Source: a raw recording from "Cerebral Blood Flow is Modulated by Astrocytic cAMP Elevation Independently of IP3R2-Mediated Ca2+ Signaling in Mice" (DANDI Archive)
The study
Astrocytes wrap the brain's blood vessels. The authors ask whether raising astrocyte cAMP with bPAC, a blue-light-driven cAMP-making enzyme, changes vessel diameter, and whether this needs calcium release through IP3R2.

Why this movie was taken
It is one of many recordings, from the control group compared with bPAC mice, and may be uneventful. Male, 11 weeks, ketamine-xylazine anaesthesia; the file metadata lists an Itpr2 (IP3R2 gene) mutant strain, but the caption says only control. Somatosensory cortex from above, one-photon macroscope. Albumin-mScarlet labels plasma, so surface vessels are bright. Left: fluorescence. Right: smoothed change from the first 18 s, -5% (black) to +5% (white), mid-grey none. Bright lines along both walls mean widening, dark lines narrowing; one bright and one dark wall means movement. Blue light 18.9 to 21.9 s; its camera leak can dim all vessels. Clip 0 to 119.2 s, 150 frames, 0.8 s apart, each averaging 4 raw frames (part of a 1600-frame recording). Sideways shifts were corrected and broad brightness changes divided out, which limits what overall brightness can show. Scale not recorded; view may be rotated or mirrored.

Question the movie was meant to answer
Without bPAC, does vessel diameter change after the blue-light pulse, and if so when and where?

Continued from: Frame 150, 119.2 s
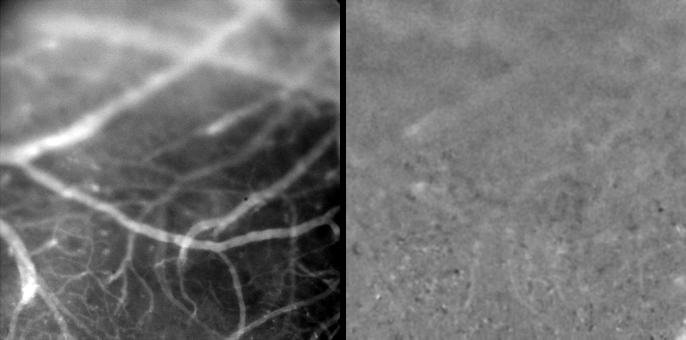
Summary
Smooth muscle tone sets arteriole width. Whether astrocyte calcium controls that tone is disputed in other work (PMC10487464). Without bPAC, blue light should not raise astrocyte cAMP here, so the movie mainly shows resting circulation. Plasma albumin-mScarlet outlines vessels whose identity as arteries or veins is not labelled.

The clearest activity is in the long lower vessel, probably an arteriole. Throughout the clip it widens in short patches, about 30 in all. Each adds roughly 3 to 8% to the local width, spans about one to two vessel widths and mostly lasts 3 to 8 s. Patches are present before the light (0 s, 9.6 to 14 s), at the pulse (19.2 to 31 s) and later, with a bout at about 81 to 91 s. The crossing vessel and the part of the main trunk that could be measured show none. Many vessels dim together from 19.2 s and recover by 22.4 s, best explained by camera leak. Small round spots between vessels brighten from about 20.0 s, peak at 22.4 s and are half gone by about 28 s. The wide, blurred vessel swings in brightness every 7 to 10 s.

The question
No large surface vessel shows a sustained diameter change over about 97 s after the pulse. There is a small, brief widening around the light: the long lower vessel's average width goes from about 0.2% below its mean (10 to 18 s) to 0.6% above it (22.4 to 27 s) and is back by about 31 s. Within it, one stretch beside the junction widens by about 6% on both walls at 20.8 to 24.8 s, and the descending branch by about 4% at 28 to 30 s. This is no larger than the spontaneous rise at 84 to 88 s (about 0.9%), and it starts from a narrow phase at 16 to 18 s, so one pulse cannot show that light caused it. The caution is real: blue light alone relaxes surface arterioles in naive mice (PMC5290324), and in another control here a 3 s pulse was followed by about 2% widening of an arterial-looking branch, peaking 4 to 6 s after light onset. The descending branch and an edge vessel also narrow slowly by 1 to 2%, which cannot be separated from image drift. The movie cannot test IP3R2 involvement.

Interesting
1. The long lower vessel relaxes patch by patch, returning to the same sites, especially the junction and the stretch beside it. Several of these sites are also active in another recording of the same mouse. The widening is well supported, because the walls move apart or one moves while the other stays; that it reflects local smooth muscle is a moderate-confidence inference. Imaging smooth-muscle calcium along this vessel would test whether some cell groups act as local pacemakers.

2. The round spots follow the light and outlast it. They do not appear in the same mouse with a 0.2 s pulse, which makes a dose-dependent light effect plausible. Penetrating vessels or capillaries may fill or widen, but a slow focus shift, or a light-induced fluorescence change in these structures, would look alike. Repeated pulses at graded power with sham trials, and two-photon imaging at depth, would separate these.

3. The wide, blurred vessel's swings lie in the usual vasomotion range near 0.1 Hz, but much of the change sits along one flank and part is a sideways shift. Movement, blood volume and tone remain open, and brightening of the deeper, slender vessel as it fades (87.2 to 88.8 s, 118.4 s) is occasional rather than consistent. Recording respiration and blood pressure while imaging several depths could separate them.

